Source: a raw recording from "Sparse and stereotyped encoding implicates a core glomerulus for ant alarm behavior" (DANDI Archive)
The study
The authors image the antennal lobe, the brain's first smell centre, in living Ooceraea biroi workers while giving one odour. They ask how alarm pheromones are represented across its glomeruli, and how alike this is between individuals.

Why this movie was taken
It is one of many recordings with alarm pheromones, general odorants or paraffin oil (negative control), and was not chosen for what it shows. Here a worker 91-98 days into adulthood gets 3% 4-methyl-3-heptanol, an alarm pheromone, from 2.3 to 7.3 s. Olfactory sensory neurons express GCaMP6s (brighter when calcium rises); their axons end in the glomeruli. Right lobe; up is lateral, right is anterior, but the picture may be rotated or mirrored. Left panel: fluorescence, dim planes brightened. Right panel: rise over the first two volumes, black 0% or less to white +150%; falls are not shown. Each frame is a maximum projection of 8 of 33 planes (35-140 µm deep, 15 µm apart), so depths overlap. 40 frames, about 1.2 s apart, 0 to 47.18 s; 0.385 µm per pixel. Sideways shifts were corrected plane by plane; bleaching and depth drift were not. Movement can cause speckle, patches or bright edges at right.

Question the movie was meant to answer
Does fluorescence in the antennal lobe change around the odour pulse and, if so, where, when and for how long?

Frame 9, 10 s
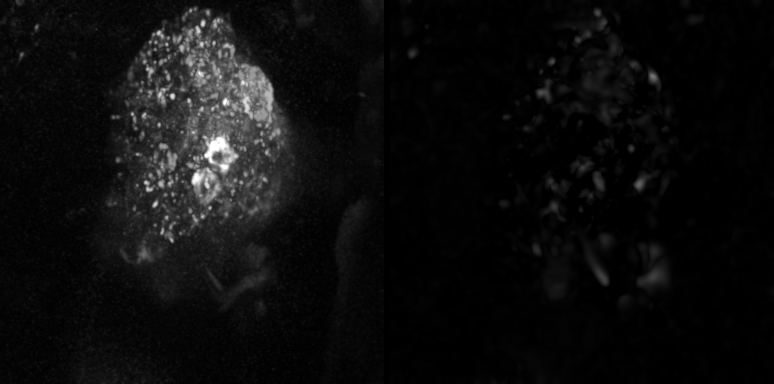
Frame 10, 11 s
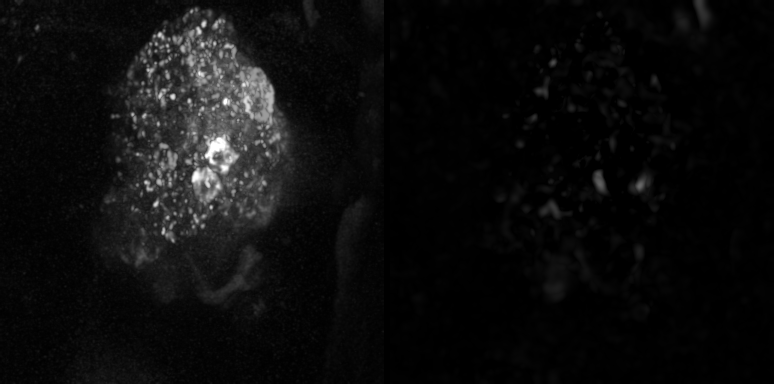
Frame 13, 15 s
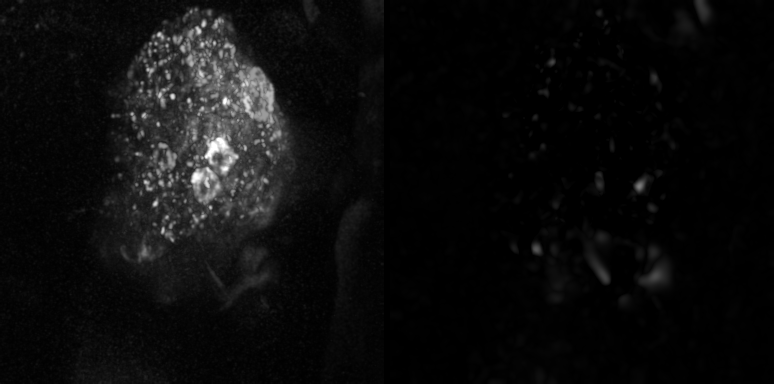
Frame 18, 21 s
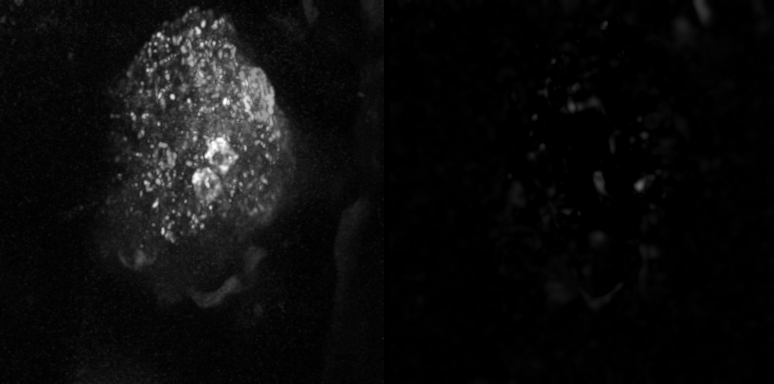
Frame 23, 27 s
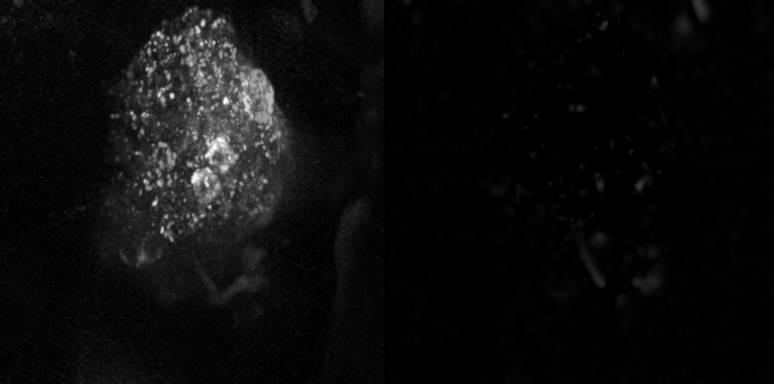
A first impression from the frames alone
One small site brightens around odour offset and stays raised for roughly 25 to 30 s after a roughly 5 s pulse. Seen: the gain appears at 7-8.5 s, stays near 60-75% to 15 s and about 60% until 22 s, then declines as a short row of spots to its earlier level by 35-39 s, in one place whatever form the strands outside the lobe take. At 46-47 s the outside tissue looks as it did during the plateau, yet the site is dark, so tissue position alone does not recreate the gain. Inference: sensory terminals hold calcium long after the valve closes, through lingering ligand, slow receptor deactivation, continued firing or slow clearance. GCaMP6s decay alone seems too fast for a plateau of more than ten seconds. A persistent input could help keep an alarm state going.

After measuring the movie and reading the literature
Alarm scent lights one spot for 25 seconds
In one living ant, a tiny spot in the brain's first smell centre brightens after a 5-second puff of alarm scent and takes about 25 seconds to fade, and it does so in both recordings of that scent that we could open, so it is probably a real but ordinary smell response.

Two tests that would settle this could not be run: the full depth stack and a paraffin oil control. What follows rests on 2 of 2 recordings of 4-methyl-3-heptanol in one ant.

The antennal lobe answers this alarm pheromone at one compact place, about 3.7 µm across, between the lower bright ring and the anterior margin. It is flat for six frames, starts at frame 7, reaches 33% at frame 8, stays at 32-49% to frame 18 and is back near baseline by frames 31-33. The fluorescence shows the same course. The first reader's observation stands.

Is it calcium or moving tissue? The image shifts little, the tissue does not jump at frames 7-8 in either recording, and regression on the rest of the picture leaves the step. The second recording has its strongest persistent rise two pixels away, at the same frame and of the same size. Against this, a ring edge and an outside strand step at nearly the same time, the site correlates with a movement or bleaching component in both recordings, and the repeat is noisier: its trace dips twice, and a larger step occurs elsewhere at frame 28. Movement triggered by the odour in the same way twice is not excluded. I put a real response at about 85%.

'Around odour offset' misleads. The group treats frames 1-5 as baseline before responses usually begin and frames 9-14 as the peak. Onset at frame 8 is therefore normal delay. A 4-methyl-3-hexanol ant shows several sites with the same onset and slow declines, so slow tails are not peculiar to this spot; the other two ants' sites were not clean enough to count.

With 4-methyl-3-heptanone the registered place does not rise: -12%, against 63% and 39% with the alcohol by the same measure. That suits PG_a, described as answering the alcohol and not the ketone, but it is one moving recording and the identity is inferred.

The cause of the long tail is untested. Lingering vapour, continued firing, slow receptor closing and slow calcium clearance all fit, and no link to an alarm state was measured. The eight-plane projection may also hide or merge depths, so size and amplitude are approximate.

The source paper could not be opened. Its follow-up reports earlier responses of PG_a and PG_b in 90-day-old ants and lists them as time series in a caption. Slow returns are also described in Camponotus. This is an ordinary example of a known response; only its duration at 3% in one ant might be unreported.

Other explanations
1. Depth drift or odour-triggered movement bringing a bright neurite into a sampled plane (about 12%). For: ring edge and outside strand step within about two frames; site correlates with movement/bleaching components (r -0.70, -0.79); in the repeat the same step statistic is larger at an unrelated frame 28 (40 against 37). Against: same place and onset in 2 of 2 trials, no tissue jump at onset, step survives regression. Odour-triggered movement repeated in the same way could mimic this and is not excluded.
2. True OFF response to valve closure (about 5%). For: steep rise at 7.3-8.5 s. Against: the published analysis expects responses in frames 9-14; the 4-methyl-3-hexanol ant has the same onset.
3. Mechanical or solvent response to switched air (about 5%). No paraffin oil movie to test. Against: no rise with the ketone in 1 of 1; the follow-up checked each ant with paraffin oil.
4. If the response is real: lingering vapour, continued firing, slow receptor closing or slow calcium clearance; not separable here.

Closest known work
Nearest opened: PMC11265976. Same: species, indicator, method, odours; few glomeruli answer alarm pheromones; PG_a answers 4-methyl-3-heptanol but not 4-methyl-3-heptanone; area taken over frames 6-40; slower decline of PG_b to 3-hexanone in old ants. Differs: plotted at 48%, and persistence to the alcohol is not discussed in the passages read. Left as new: at most a measured 25 s tail at 3% in one ant.
PMC2841603 (opened): Camponotus fellah projection neurons, 1 s odour, mostly slow return over several seconds, some prolonged; different cell type and odours, shorter tail.
PMC4994068 (not opened, abstract): sustained peripheral responses in Drosophila sensory neurons. PMC11449909 (not opened): duration coding in moth sensory neurons. PMC13733831 (opened, no match).

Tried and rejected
Sideways motion and tissue jump at onset: too small to explain the rise. Bleaching: about 17% smooth fall, cannot make a local rise. Display scaling: rise also in the fluorescence panel. Component regression: does not remove the step in either recording. Step statistic in other windows: frame 8 is highest in this movie (25, others 14 or less), but in the repeat frame 28 exceeds frame 8 (40 against 37), so step size alone is not decisive there. Fluorescence-panel step maxima also give larger isolated steps at frames 28 and 31 here and 28 in the repeat, elsewhere in the lobe. rec_15992661 spot (290,192): a granule-like point appearing at frame 9, largely explained by movement components (residual 8-24 of 34.5); not counted. rec_15996786 (207,92): early partial rise and no full decay; not counted. The earlier chance figure of 0.0004 is withdrawn: it assumed unrelated maxima fall evenly over the lobe.
Projection: the 8-plane maximum (15 µm apart) could merge depths, hide part of a glomerulus or show a neurite moving in depth; the two-volume baseline and largest-plane rule inflate dF/F. These affect size and amplitude and leave rival 1 open.

